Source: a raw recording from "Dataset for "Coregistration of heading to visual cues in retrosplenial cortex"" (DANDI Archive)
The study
The authors image calcium activity in posterior dysgranular retrosplenial cortex of awake, head-fixed mice inside a round, air-floated chamber with visual cues on its wall, to ask how this cortex aligns the sense of heading with visual landmarks. Across the collection, heading relative to the wall changes by motor, by the mouse's paws or by turning the mouse; local neurons or incoming axons are imaged.

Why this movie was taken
It is one of many recordings, not chosen for what it shows. Male mouse SKKS088 expresses GCaMP6s in excitatory neurons (Slc17a7-Cre; brighter when calcium rises with firing). A motor turns the chamber with the first of two cue sets, swapped between recordings; this is the first rotation block, lit according to the protocol. One two-photon fluorescence panel, 1.63 µm per pixel, about 780 µm across. 150 frames, 0.4 s apart, 0-59.6 s (timed at 10 raw frames/s as in the paper; the file states about 20). Heading starts at 10 degrees and changes about 21 degrees per second; full turns end at 17.4, 34.8 and 52.2 s. Cue positions are not recorded. Each frame averages 4 raw frames, so brief events are blurred; central crop, reduced and smoothed, contrast fixed. Sideways motion is corrected; focus shifts and bleaching are not. The picture may be rotated or mirrored.

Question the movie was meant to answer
Does the activity of individual neurons vary with heading relative to the chamber, and is any such relation repeated from turn to turn?

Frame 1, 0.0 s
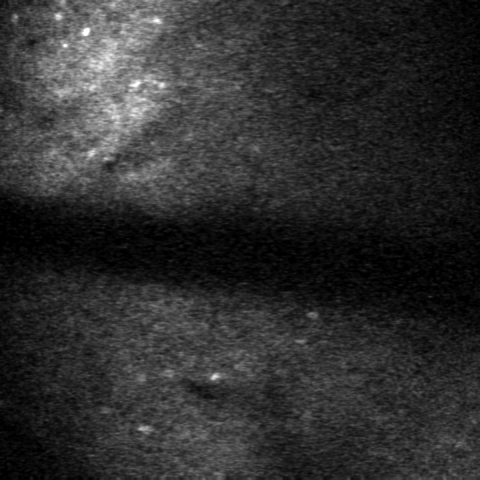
Excitatory neurons of the posterior dysgranular retrosplenial cortex carry GCaMP6s here, so each cell reports its own firing: spikes open voltage-gated calcium channels, calcium binds the sensor, and fluorescence rises quickly but takes a second or more to fade. In other work, this cortex receives visual input and head-direction signals, and some of its neurons fire over a limited range of headings, which could tie an internal compass to landmarks. The motor now carries the cues around a fixed head, so visual heading changes while vestibular signals of head rotation should be absent. A cell tuned to the cues should brighten at the same heading on each turn, about every 17 s, with sensor decay smearing its response toward later headings.

At 10 degrees, most cell bodies are dim, and only a scattered few, roughly 10 µm across, stand out on both sides of a broad dark band. That band is probably the shadow of a large surface vessel, whose blood absorbs light; the small dark gap beside one bright cell may be another vessel. The diffuse glow, strongest on one side, comes mainly from dendrites, axons and out-of-focus cells, and its unevenness probably reflects expression or optical access. One frame cannot separate firing from high resting fluorescence.

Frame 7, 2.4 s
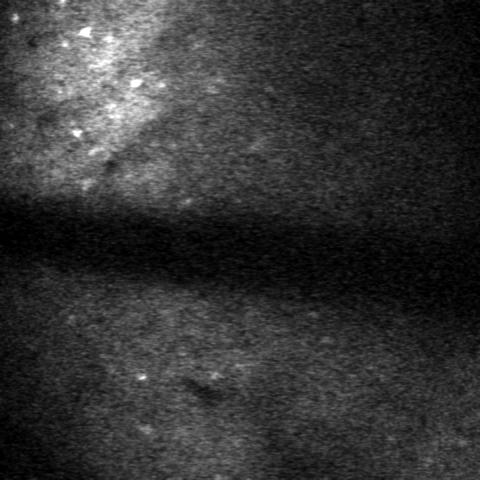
Different excitatory neurons are now active, so the bright set is changing while much of the population stays dim. As heading moves from 10 to about 60 degrees, one cell in the brighter tissue turns on by about 0.8 s (near 27 degrees) and stays bright, implying continued or repeated spiking. Across the vessel shadow, another brightens more gradually from about 1.6 s, while two of its neighbours that were bright at the start fade over one to two seconds, as expected when firing stops and GCaMP6s releases calcium.

At 2.4 s a further neuron brightens abruptly, probably from a burst, and several weaker spots appear with it. This could be shared drive, though a small focus shift might contribute; a steady neighbour and the fading cells argue against a uniform brightening. These opposite changes show that at least some of the initial bright signals reflected activity. They could follow the passing cues, but also arousal, movement or rotation onset; only repetition near 20 s can favour heading.

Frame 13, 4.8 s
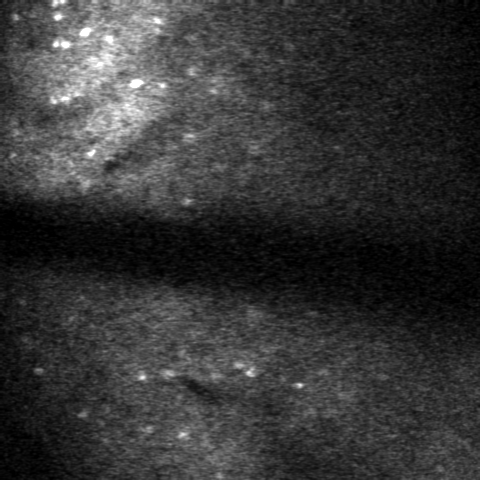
Excitatory neurons on both sides of the vessel shadow are recruited in a near-synchronous wave as heading moves from about 60 to 109 degrees. By 2.8–3.6 s roughly a dozen cells, most of them in the brighter tissue, rise together, and the diffuse neuropil glow climbs about 15% on both sides. Shared timing across somata, dendrites and axons points to a common drive, such as arousal, movement or a broad response to the moving cues, more than to each cell's own preferred heading.

Smaller handovers ride on this wave. In the brighter tissue, one cell fades between 2.8 and 3.6 s while a neighbour about 40 µm away is strong at 4.8 s, and across the shadow several cells near the small dark gap follow at 4.0–4.8 s. The brightest cell has stayed lit since 2.4 s, so it is firing repeatedly or has high resting fluorescence. A small focus shift could reveal some cells, but opposite changes in close neighbours are harder to explain that way. The repeat of this heading range falls near 20–22 s.

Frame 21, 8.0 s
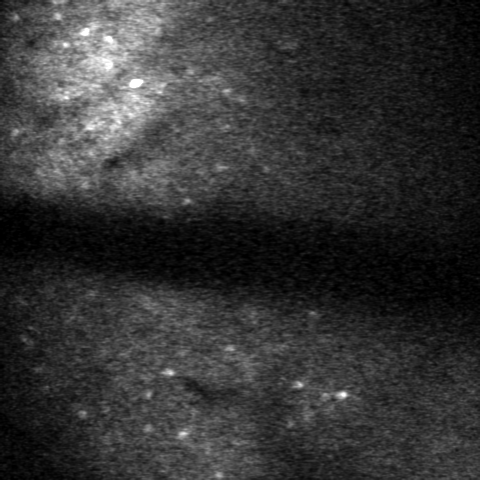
The active set of excitatory neurons turns over again as heading moves from about 109 to 176 degrees, and the recruitment seen at 4.8 s gives way to a smaller group. In the brighter tissue, the cell beside the brightest neuron is dark by 5.2 s, while the one near the small dark gap fades over about two seconds, consistent with firing stopping and calcium clearing. Another cell peaks near 6.0–6.4 s (about 134–142 degrees) and is dim by 6.8 s.

Across the vessel shadow, a close pair fades by about 6.4 s as two cells roughly 150 µm away come on. One of these keeps rising and is strong at 7.6–8.0 s, suggesting sustained firing. Several neighbours stay lit, so focus drift alone is unlikely. Sequential activity fits differing preferred headings, but a passing arousal or movement bout could also explain the decline. The late risers should return near 24–25 s if heading drives them.

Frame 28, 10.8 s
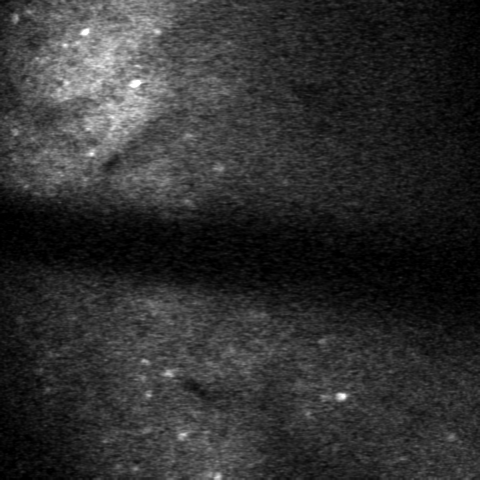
Excitatory neurons keep trading activity as heading moves from about 176 to 233 degrees, mostly in brief, staggered events. Across the vessel shadow, one cell flares near 8.8 s (about 192 degrees) and is dimmer by 9.6 s, when a neighbour roughly 40 µm away is at its brightest. In the brighter tissue, a cell beside the small dark gap rises from 8.8 s, peaks near 10.0 s (about 217 degrees) and then fades, which fits a short burst followed by calcium clearance.

The two late risers now separate: one dims over about two seconds while the other stays bright through 10.8 s. Shared arousal or a focus shift would not easily split them. The persistent cell has now been strong across more than 60 degrees, so it may be broadly tuned, or driven by something slower than the cues. If heading drives the brief events, they should recur near 26–27.5 s.

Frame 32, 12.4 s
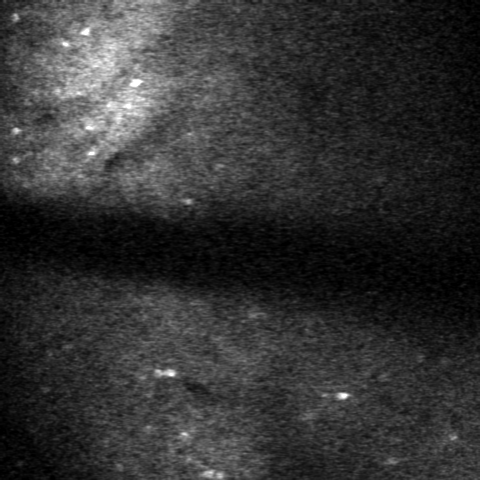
A new pair of excitatory neurons becomes active as heading moves from about 233 to 266 degrees, while others fall silent. Across the vessel shadow, the cell beside the small dark gap, already active, strengthens, and a neighbour about 20 µm away joins it at 11.6 s (about 250 degrees). Both are strong at 12.0 s, so they may share input, while two weaker cells nearby fade and stay dim, as expected when firing stops.

In the brighter tissue, the brightest neuron and several neighbours, including the vessel-edge cell, decline over about a second to a low at 12.0 s and recover by 12.4 s, shortly after a dip in the neuropil glow. The tissue between the cells keeps its pattern at 12.0 s, so a brief shared drop in firing fits better than movement through the focal plane, though a small focus change cannot be excluded. The pair does not dip, so this drop is not universal. The persistent cell remains bright throughout, now across about 90 degrees. The pair's repeat would fall near 29–30 s.

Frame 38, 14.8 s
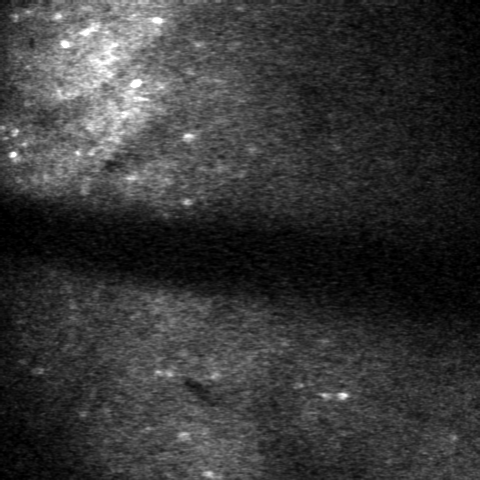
Excitatory neurons hand activity on again as heading moves from about 266 to 316 degrees, most clearly in a small cluster at the edge of the brighter tissue. One cell there stays strong until about 14.0 s and then fades, while a neighbour roughly 40 µm away rises from 13.6 s and is brightest at 14.8 s. Because the first cell outlasted the brief dip at 12.0 s by over a second, its 12.4 s signal was probably firing.

The cell beside the dark gap has faded by 13.6 s, and several well-separated cells in the brighter tissue come on at 14.0–14.8 s, one of them beside the curved shadow. Across the shadow, the pair splits: the gap-side member loses more than half its signal, while its partner 20 µm away holds steady, so any shared input does not set how long each fires. The persistent cell now spans about 140 degrees, and an adjacent cell joins it at 14.8 s, so narrow tuning looks unlikely for it. A small focus change may add some late spots. The newest risers should return near 32 s if heading drives them.

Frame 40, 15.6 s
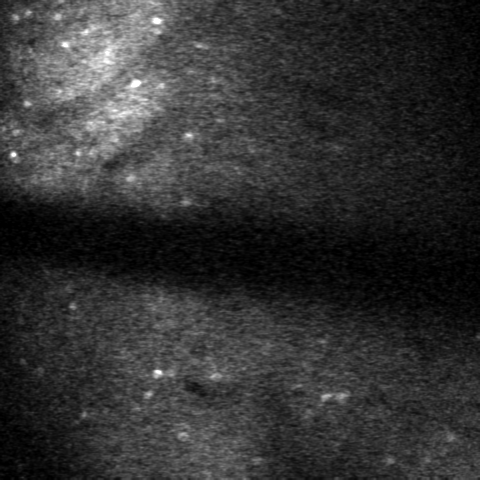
The longest sustained response now ends while other excitatory neurons take over, as heading moves from about 316 to 333 degrees. The persistent cell across the vessel shadow weakens at 15.2 s and again by 15.6 s, while the neighbour that joined it holds its signal, so the two are not simply sharing one drive. Its activity spanned about 140 degrees, so a cue response would be broad, and a slow state change remains possible.

Near the dark gap, the lasting member of the earlier pair is strong at 15.6 s as its partner continues to fade, and another cell about 40 µm away appears. In the brighter tissue, a cell comes on at 15.2 s and stays, while the diffuse glow falls, perhaps from less neuropil activity. The gap has shrunk, though, so a focus shift may contribute. The new risers should return near 32.6–33 s if heading drives them.

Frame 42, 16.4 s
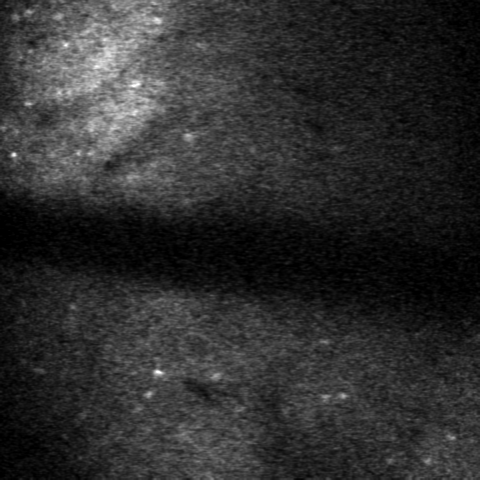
Many excitatory neurons lose signal together as heading moves from about 333 to 349 degrees, but the optical plane has probably moved as well, so this is weak evidence for a shared drop in firing. In the brighter tissue, the brightest cell dims stepwise over 0.8 s, and several neighbours shrink or fade with it. Across the vessel shadow, a ring-shaped cell, probably seen through its sensor-poor nucleus, is lost by 16.4 s. Meanwhile the dark gap across the shadow lengthens and other small dark spots appear, as expected if tissue shifted in depth; GCaMP6s usually clears more gradually than the fastest losses here.

The strong neuron near that gap and its partner about 40 µm away persist, so their activity probably continues. In the adjacent pair, the former persistent cell stays weak while its neighbour dips at 16.0 s and is clearer at 16.4 s, which fits their separate drive but could partly reflect focus. No cell can yet be called heading-tuned; the first turn ends at 17.4 s.

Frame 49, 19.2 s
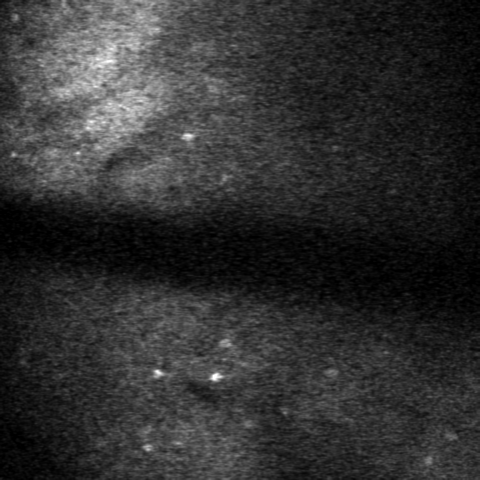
Several excitatory neurons begin or strengthen activity as the second turn starts, with heading passing from about 349 through 10 to 47 degrees. Across the vessel shadow, the cell at the edge of the small dark gap climbs from faint at 16.8 s to strong by 18.4 s, and stays strong, implying sustained spiking. It is the cell that was bright there from 10 to about 50 degrees at the start of the first turn, so it is a candidate repeat. In the brighter tissue, a cell that was weak at 17.6 s is bright at 18.4–18.8 s (about 31–39 degrees), then dims slightly. Another across the shadow peaks near 18.4 s, and one more appears at 19.2 s.

Meanwhile, the adjacent pair fades by 17.6 s and the strong neuron's 40 µm partner is largely lost early, while that neuron persists. The curved vessel-like shadow in the brighter tissue changes, so focus may contribute, but these staggered rises favour firing.

The 31-degree response comes from a different neuron than the first turn's 27-degree onset, about 180 µm away and dark at that heading before, while the first-turn cell now stays silent. Neither repeats its earlier response.

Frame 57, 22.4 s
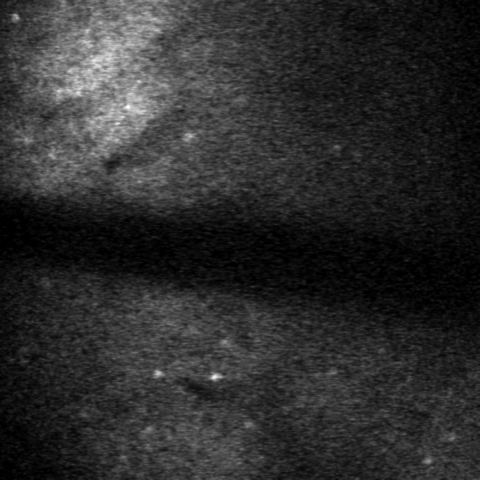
Most activity near 4.8 s has no clear counterpart as heading passes 47 to 113 degrees again: excitatory neurons still trade activity, but only about a quarter as many cells are bright as on the first turn, and few join near the small dark gap. The brighter-tissue cell that came on near 31 degrees stays strong until 21.2 s (88 degrees) and fades by 22.0 s, so it spiked for several seconds. On the first turn the same cell was dark until about 80 degrees and then only modestly active, so this heading range does not set its firing.

Deeper in that tissue another neuron peaks at 21.2–22.0 s and then dims, as after brief firing. Across the vessel shadow, two far-edge cells about 50 µm apart strengthen at 20.4–20.8 s, then weaken unequally. The strong gap-side neuron dips then and recovers by 21.2 s, so a focus shift may contribute, but its signal now spans about 100 degrees. It had faded by about 60 degrees on the first turn, so its return is not a match in width.

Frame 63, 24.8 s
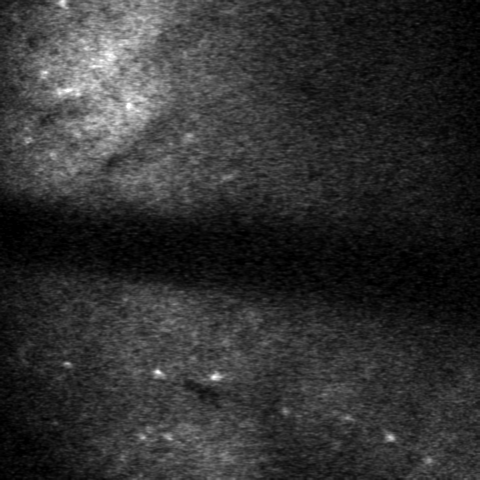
Excitatory neurons recruit a new set on both sides of the vessel shadow as heading moves from about 113 to 163 degrees. Across the shadow, one cell near the far edge builds unevenly from faint at 23.2 s to strong at 24.8 s, suggesting repeated spiking. Another, nearer the gap, peaks around 24.0 s and then dims, while a close pair becomes clear only at 24.8 s. In the brighter tissue, a neuron brightens at 24.0 s and stays on; it is not the cell that responded at 134–142 degrees in the first turn, which remains dark.

The far-edge riser falls in the 24–25 s window predicted from the first turn's late risers, but it lies about 100 µm from the strongest of them, and those earlier cells are silent. The timing match is therefore a different neuron rather than a repeat. The gap-side neuron remains bright, now across about 150 degrees, so narrow tuning is unlikely for it. The gap and fine dark streaks still change shape, so focus may reveal some cells, but staggered onsets beside steady neighbours favour firing.

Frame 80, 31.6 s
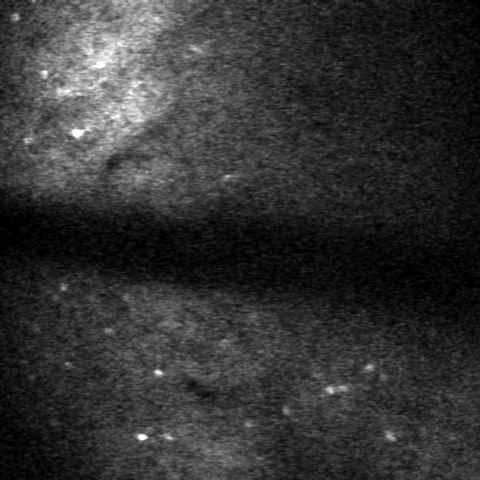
Excitatory neurons divide into brief and sustained responders as heading moves from about 163 to 304 degrees. In the brighter tissue, one neuron switches on by 26.0 s (about 188 degrees) and stays strong through 31.6 s, suggesting repeated spiking. It is the cell that fired near 27–75 degrees on the first turn. Two others are bright at 27.2–28.0 s but lost by 30.4 s, fitting shorter bouts followed by calcium clearance. Across the vessel shadow, one member of the close pair becomes intense by 26.0 s and stays so.

The gap-side neuron drops at 28.0 s after spanning more than half a turn, while a cell about 60 µm away flares from 26.8 to 28.8 s. Nearer the far edge, three cells emerge from 28.0 s and remain visible at 31.6 s, perhaps through shared input.

The flare falls in the predicted 26–27.5 s window but is not either first-turn cell, and those stay dark. Of the first-turn gap pair, one member is silent when its return was due near 29–30 s, and the other has been bright since 11.6 s, so neither repeats. Focus still drifts, but opposite changes among neighbours favour firing.

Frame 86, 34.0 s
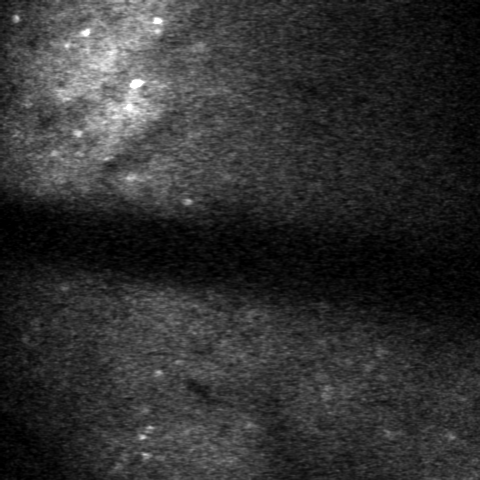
A new group of excitatory neurons in the brighter tissue becomes active together as heading moves from about 304 to 353 degrees. Three cells roughly 110–120 µm apart strengthen by 32.0–32.4 s (312–320 degrees), and the brightest jumps within one frame and stays strong through 34.0 s, implying continued spiking. Two of the three also lit together near 27 s, about 100 degrees earlier in heading, which favours shared input, arousal or movement over a common preferred heading.

Meanwhile the neighbour on since 26.0 s fades gradually over two seconds, as do the three far-edge cells across the vessel shadow, fitting falling spike rates and calcium clearance. A cell beside the curved shadow is on by 32.4 s and peaks near 33.2 s, and another at the vessel edge builds until about 33.6 s.

The curved-shadow cell and a second, smaller cell in the same tissue are the clearest repeats so far: both lit at the same sites at 14.8–15.2 s and return here at about 315–340 degrees. Other cells that rose with them at 14.8 s do not return, so a third turn is needed.

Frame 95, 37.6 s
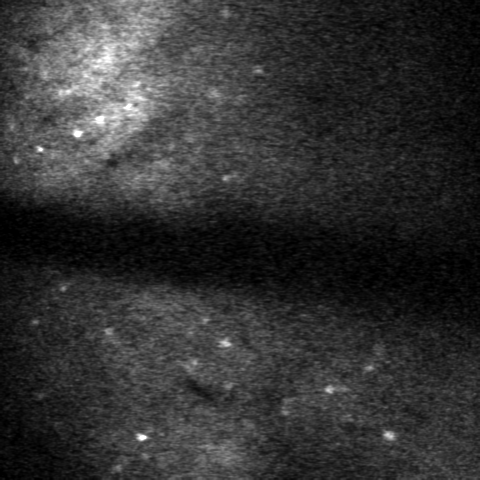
Excitatory neurons shift activity away from the group of three as the third turn begins, with heading passing from about 353 through 10 to 68 degrees. Two of its members fade by about 36.0 s, while the brightest declines gradually and is weak by 37.6 s. These unequal decays suggest that any shared input did not set how long each cell fired. About 125 µm from the brightest, the neuron that had been on from 26.0 s recovers from a brief trough at 34.4 s, is strong by 35.2 s (18 degrees) and stays bright, implying repeated spiking; a neighbour roughly 40 µm from it appears at 36.0 s, dips, then strengthens by 37.6 s.

Across the vessel shadow, one cell brightens sharply by 36.0 s (35 degrees), and another near the far edge builds more slowly.

The 18-degree brightening comes from the same neuron as the first turn's 27-degree onset, but that neuron was silent over this range on the second turn and had already fired through half of it, so its return is a weak case for heading. The cell at the gap's edge, active early in both previous turns, stays dark, arguing against a reliable heading response there, although a focus shift could hide it.

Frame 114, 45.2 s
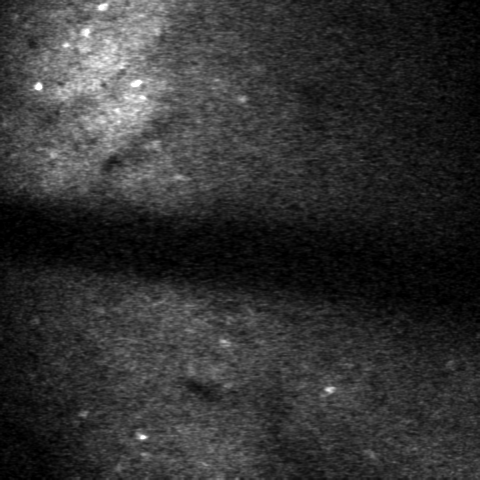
Excitatory neurons in the brighter tissue hand over again as heading moves from about 68 to 225 degrees. The neuron bright at 35.2 s is still strong at 38.8 s (93 degrees) and weak by 40.0 s (about 118 degrees). A cell that faded near 88–105 degrees on the second turn was a different neuron, about 180 µm away and dark now, so similar fading times do not amount to a repeat. Its neighbour dims sooner.

The brightest neuron comes on again by 38.8 s and stays bright through 45.2 s, implying repeated spiking across about 130 degrees, while its partner roughly 40 µm away fades by 42.8 s. A third appears by 41.6 s (151 degrees) and builds to 44.0 s; it was not the second-turn cell that came on at 147 degrees.

Across the vessel shadow, a neuron that has been bright since about 26 s is joined at 38.4–38.8 s by another about 30 µm away, which then fades first, so any shared input is incomplete. That first neuron has now stayed lit through more than a full turn, which no single preferred heading explains. Another, strong through 44.0 s, drops by 45.2 s. Steady neighbours argue against focus drift alone.

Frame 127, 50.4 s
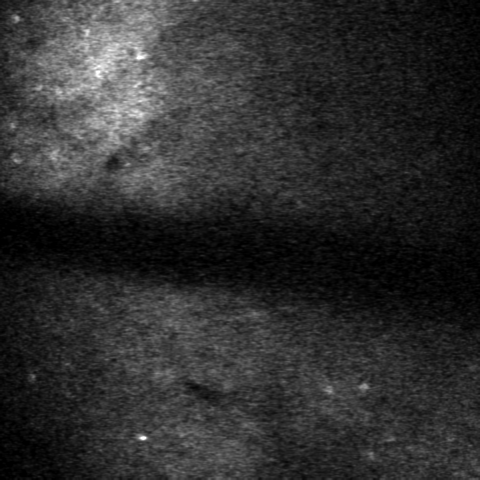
Excitatory neurons in the brighter tissue fall silent one after another as heading moves from about 225 to 333 degrees, and the best candidate repeat fails. Two cells strong at 45.2 s decline separately: one weakens from about 48.0 s, while the other stays clear until then and is nearly lost by 49.6 s. These slow decays fit falling spike rates and calcium clearance.

At 312–333 degrees (49.4–50.4 s), the group of three does not reappear, and the two cells that lit near here on both earlier turns, one of them beside the curved shadow, stay dark. One cell strengthens at 48.8–49.6 s and another lights only at 50.4 s. The earlier events were therefore perhaps driven by arousal or movement, or were unreliable, although focus drift could hide some cells.

Across the vessel shadow, one neuron fades from 46.8 s as a neighbour about 55 µm away rises by 48.0 s, a handover that focus alone explains poorly. Another has stayed bright since about 26 s, through every heading, from repeated firing or high resting fluorescence in the current plane. The first-turn gap pair is dark near 250 degrees and only faintly lit at 48–49.6 s (about 285–318 degrees), further weakening that candidate.

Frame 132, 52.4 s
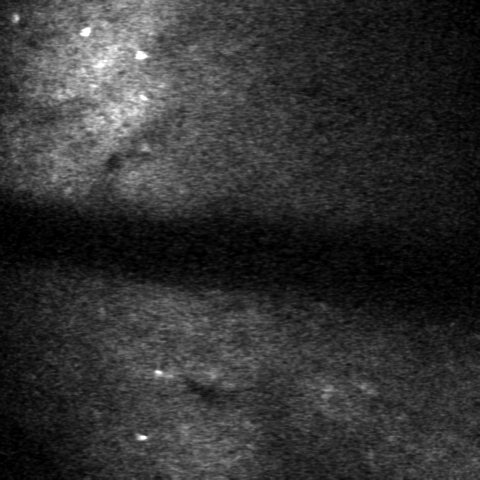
Excitatory neurons on both sides of the vessel shadow start a new round of activity as heading moves from about 333 through 360 to 14 degrees, completing the third turn. In the brighter tissue, one cell strengthens to a high level by 51.6 s (358 degrees), while another about 100 µm away climbs stepwise from 51.2 s and is still rising at 52.4 s, suggesting accumulating calcium from repeated spikes. A third appears only at 52.0 s. These staggered onsets come later in heading than the near-synchronous 312–320 degree group of the second turn, so they do not restore that candidate.

Across the shadow, two cells about 20 µm apart beside the dark gap brighten together by 51.6–52.0 s; then one fades as its partner stays strong, so any shared drive is incomplete. If these are the first-turn pair, they now fire far from 250 degrees, favouring a driver other than heading. The gap and a steady bright neighbour make a large focus shift unlikely.

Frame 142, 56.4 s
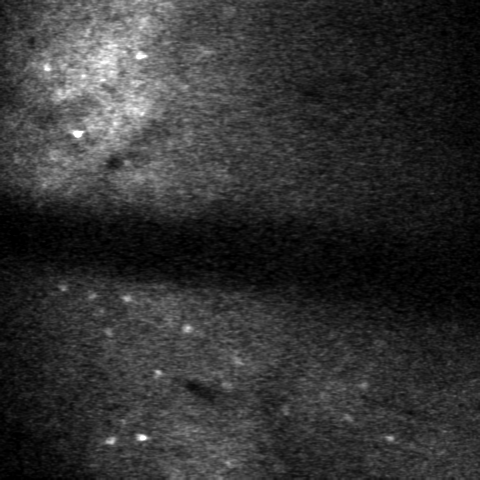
Excitatory neurons across the vessel shadow are recruited into a wider, mostly weak pattern as heading moves from about 14 to 97 degrees, while the brighter tissue hands over between fewer cells. Across the shadow, spots along the vessel edge and near the gap appear mainly from 54.4–55.2 s (about 55–72 degrees). One cell roughly 50 µm from a steadily bright neighbour builds through 56.4 s, suggesting repeated spiking. The gap-side neuron weakens only by 56.4 s. Both dark gaps change shape, so focus may reveal some faint cells.

In the brighter tissue, one of the cells that was strong at 52.4 s fades to weak by 54.4 s, while the cell about 100 µm away stays bright through 97 degrees. That cell was not active over this range on any earlier turn, so its broad bout is new. Another neuron, faint at 55.2 s, is intense by 56.0–56.4 s (88–97 degrees). It is the one that came on near 27 degrees on the first turn and spanned much of the second and early third turns, so its start is not tied to one heading. The wider recruitment recalls the first turn near 100 degrees in extent but involves largely different cells, so arousal or movement may drive it rather than heading.

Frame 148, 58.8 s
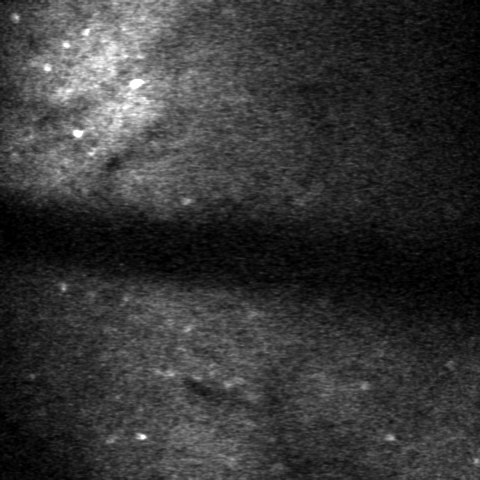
Excitatory neurons in the brighter tissue hand over once more as heading moves from about 97 to 147 degrees, while the wider recruitment across the vessel shadow subsides. In the brighter tissue, the cell bright since 50.4 s fades from about 58.0 s (130 degrees), ending its only bout of the recording so far. A neighbour about 45 µm away climbs from faint at 57.6 s to intense at 58.4–58.8 s (138–147 degrees), fitting repeated spikes. This is the brightest neuron of the first turn, which has been active over most headings, so the match to earlier responses at 134–151 degrees is not tuning. The neuron that became intense near 91–97 degrees stays so past 140 degrees, whereas on the third turn it faded by about 120 degrees.

Across the shadow, cells along the vessel edge and near the gap weaken, as does the one 50 µm from the steady neighbour, fitting the end of a shared arousal or movement bout. Several spots appear together at 58.8 s, perhaps partly through focus shift. Overall, firing turns over constantly, but no cell's relation to heading has held on every turn.

